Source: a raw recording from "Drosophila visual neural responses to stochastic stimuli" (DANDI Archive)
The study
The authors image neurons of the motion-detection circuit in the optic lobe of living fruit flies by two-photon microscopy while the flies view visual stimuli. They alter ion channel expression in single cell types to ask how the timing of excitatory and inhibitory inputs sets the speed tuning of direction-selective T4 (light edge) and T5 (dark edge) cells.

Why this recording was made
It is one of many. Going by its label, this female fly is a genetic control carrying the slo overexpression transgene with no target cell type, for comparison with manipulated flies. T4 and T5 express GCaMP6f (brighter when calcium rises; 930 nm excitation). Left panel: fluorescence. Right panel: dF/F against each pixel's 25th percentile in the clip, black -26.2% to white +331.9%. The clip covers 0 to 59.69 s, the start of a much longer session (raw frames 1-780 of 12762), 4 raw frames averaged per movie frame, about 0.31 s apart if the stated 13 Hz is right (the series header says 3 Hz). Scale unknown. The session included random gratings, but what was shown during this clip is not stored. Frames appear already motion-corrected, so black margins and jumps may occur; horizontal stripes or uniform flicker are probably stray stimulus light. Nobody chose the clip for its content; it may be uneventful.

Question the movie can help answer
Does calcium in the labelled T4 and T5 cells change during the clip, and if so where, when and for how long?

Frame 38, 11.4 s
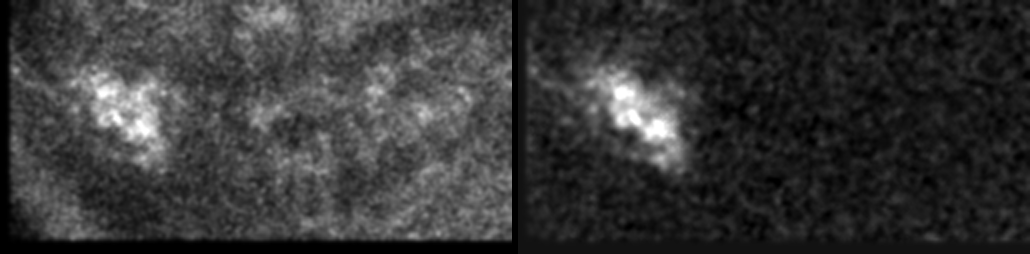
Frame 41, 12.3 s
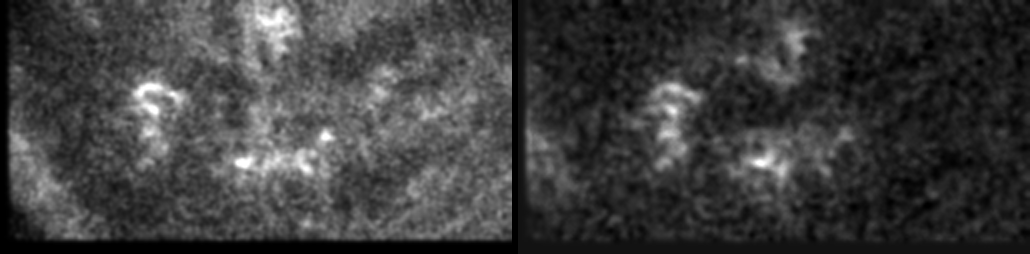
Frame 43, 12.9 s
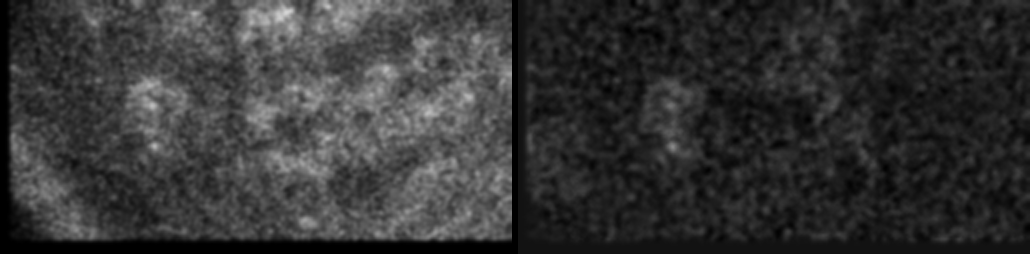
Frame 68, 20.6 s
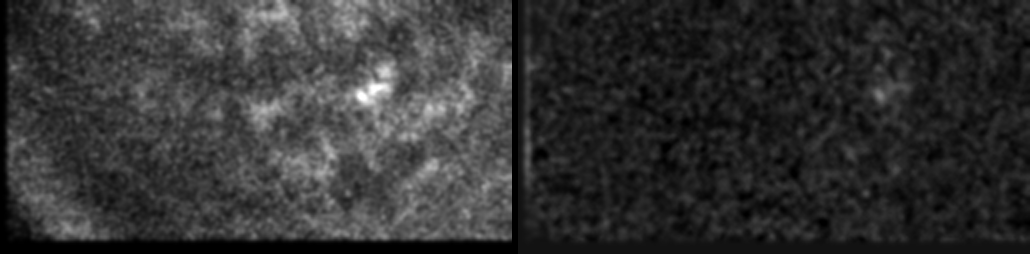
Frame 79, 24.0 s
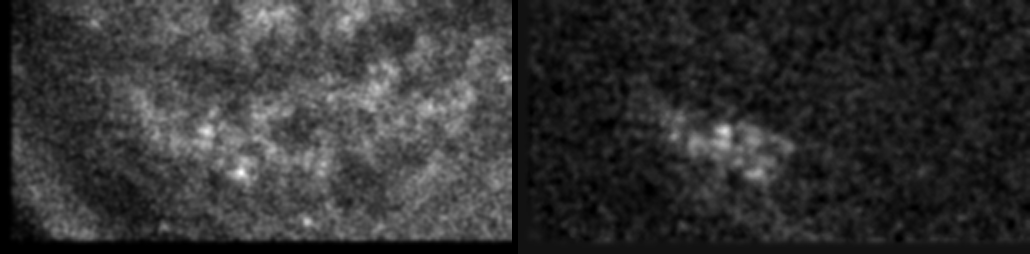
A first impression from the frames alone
One small territory carries both travel directions and, probably, both contrast polarities. Seen: the hook and stem reach the top of the scale in an inward wave (11.7 s) and an outward wave (34.5 s). The 24 s inward wave and the 46 s outward wave cross overlapping or adjoining tissue without its outline. The first two waves follow a rise in background light; the others come as it falls. Known: T4 and T5 dendrites lie in separate neuropils, and their terminals share lobula plate layers sorted by preferred direction. Inference: a dendritic layer would explain two directions but not mixed polarity, while one terminal layer would explain mixed polarity but not two directions. The notes' dendritic-layer reading is therefore incomplete. The focal volume may span adjoining lobula plate layers, or the two sweeps may not be truly opposite for these cells.

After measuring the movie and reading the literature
Two neighbouring layers carry opposite motion; one spot overlaps
In most of the flies examined, calcium waves of opposite travel direction run in two thin neighbouring bands, each active at brightening and at darkening, as known fly motion layers should be; in this fly one small spot at their left end responds in both directions, mainly at brightening.

Three decisive tests could not be run: there is no stimulus log, no second depth, and no T4-only or T5-only label. Layer and cell identity below are inference.

The first reader saw a small patch that brightened in waves travelling both ways and, it seemed, to both light and dark edges. Neither a single dendritic layer nor a single terminal layer would do that.

The four waves are real and travel right, right, left, left. All five other flies are active near the same times, so one fixed stimulus series probably drives them.

The polarity assignment was wrong. Light measured in dark pixels away from any active tissue rises around waves 1 and 3 and falls around waves 2 and 4, in five of the five flies where it could be measured. The likely order is an ON and an OFF edge one way, then an ON and an OFF edge the other way.

The single territory mostly dissolves. In this fly the two directions occupy parallel bands about 23 px apart at half resolution, and footprints match within a direction better than within a polarity (tile-swap test p = 0.005), with or without my smoothing. An offset of the same sign appears in five of six flies. Against this, one fly shows the reverse offset, footprint separation reaches significance in only three of six, and footprints overlap widely. I therefore claim the bands firmly for this fly and only as a tendency for the set.

That pattern is what T4 and T5 terminals should give in the lobula plate: one preferred direction per layer, opposite directions in neighbouring layers, ON and OFF cells sharing each layer (PMC5582866; PMC7069908). The reader's suggestion that the view spans adjoining layers is supported; the suggestion that the sweeps are not opposite is not.

The hook remains. The reader was right that it carries both directions: 91% of its pixels do. About half also exceed threshold in the OFF waves, but its outline appears with light onset and ON waves and is nearly absent when OFF waves cross it; a small OFF component cannot be ruled out. It follows the edge band outside the waves (r = 0.78). I infer T4-dominated processes where the layers meet; T4 terminals are known to respond to light onset (PMC13211874). Depth blur, a non-directional ON cell or a fly-specific active cell are not excluded. A possible counterpart was found in one of five other flies, by a search that itself catches only part of this hook.

The source paper could not be opened. Frame averaging could blur timing but could not create or reverse waves. This is ordinary, known anatomy with one unresolved detail.

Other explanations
1. Dendritic layer. For: both directions in one tissue. Against: offset bands in 5 of 6 flies, both polarities in each. About 4% for the bands; the edge band itself may be T4 dendrites.
2. One layer with truly mixed direction tuning. For: 91% of hook pixels respond both ways; large footprint overlap; no significant separation in 3 of 6 flies. Against: separation elsewhere in this fly (p = 0.005). About 5%.
3. Sweeps not opposite for these cells. Against: peak-time gradient reverses in 5 of 6 flies, and even within the hook. About 2%.
4. Motion or processing artefact. Averaging 4 raw frames (0.31 s) and optical depth blur cannot make waves or reverse them, and the result survives without my smoothing; but depth and pixel blur could merge two layers at the hook. Motion blocks did spoil rec_15982917. About 1% for the waves.
5. Hook only: non-directional or off-target ON cell, or a spontaneously active cell. For: sustained ON response, 29 s event in low light, possible counterpart in only 1 of 5 other flies. About 25%.
6. Hook only: pure optical overlap of two layers. Explains both directions, and the reversal of peak time inside the hook, but not the fixed outline at light onset. About 15%.

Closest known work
Nearest: PMC5582866 (Haag et al. 2017, eLife; opened). Same: T4 and T5 imaged together; all neurons in one lobula plate layer share nearly one preferred direction; layers 1/2 and 3/4 are opposed; ON and OFF edges tested (Fig. 4 by caption). Differs: no superimposed ON unit. Left as new: nothing about the bands; only the hook.
PMC7069908 (2019 review; opened). Same: T4 (ON) and T5 (OFF) share each layer, adjacent layers can hold opposite directions (reporting Maisak et al. 2013), and LPi cells span two adjacent layers. This answers the reader's puzzle.
PMC5047565 (2016, PLoS One; opened). Same: cardinal-direction maps of T4/T5 terminals, with selective and non-selective regions under diagonal motion. Differs: gratings.
PMC13211874 (eLife 2026; opened). Same: recordings start with ON and OFF edges in four directions to pick T4/T5 terminals; T4 terminals respond to full-field light onset. Differs: C2/C3 block.
PMC5737883 (opened). Background on T4/T5 of layer 3.

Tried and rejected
Single mixed layer for the whole tissue: rejected in this fly by band offset and tile-swap test, but the test is not significant in 3 of 6 flies. Reader's polarity grouping: rejected by light in far-dark pixels, 5 of 5 measurable flies. Hook as an equal carrier of OFF: rejected, although about half its pixels do exceed threshold in OFF waves. Bottom margin as light meter: useless, zero-filled. Correlations with the edge band included were diluted, and two flies did not separate clearly, so the band was excluded afterwards; that is a choice made after seeing the data. One hook plot failed and was redone.

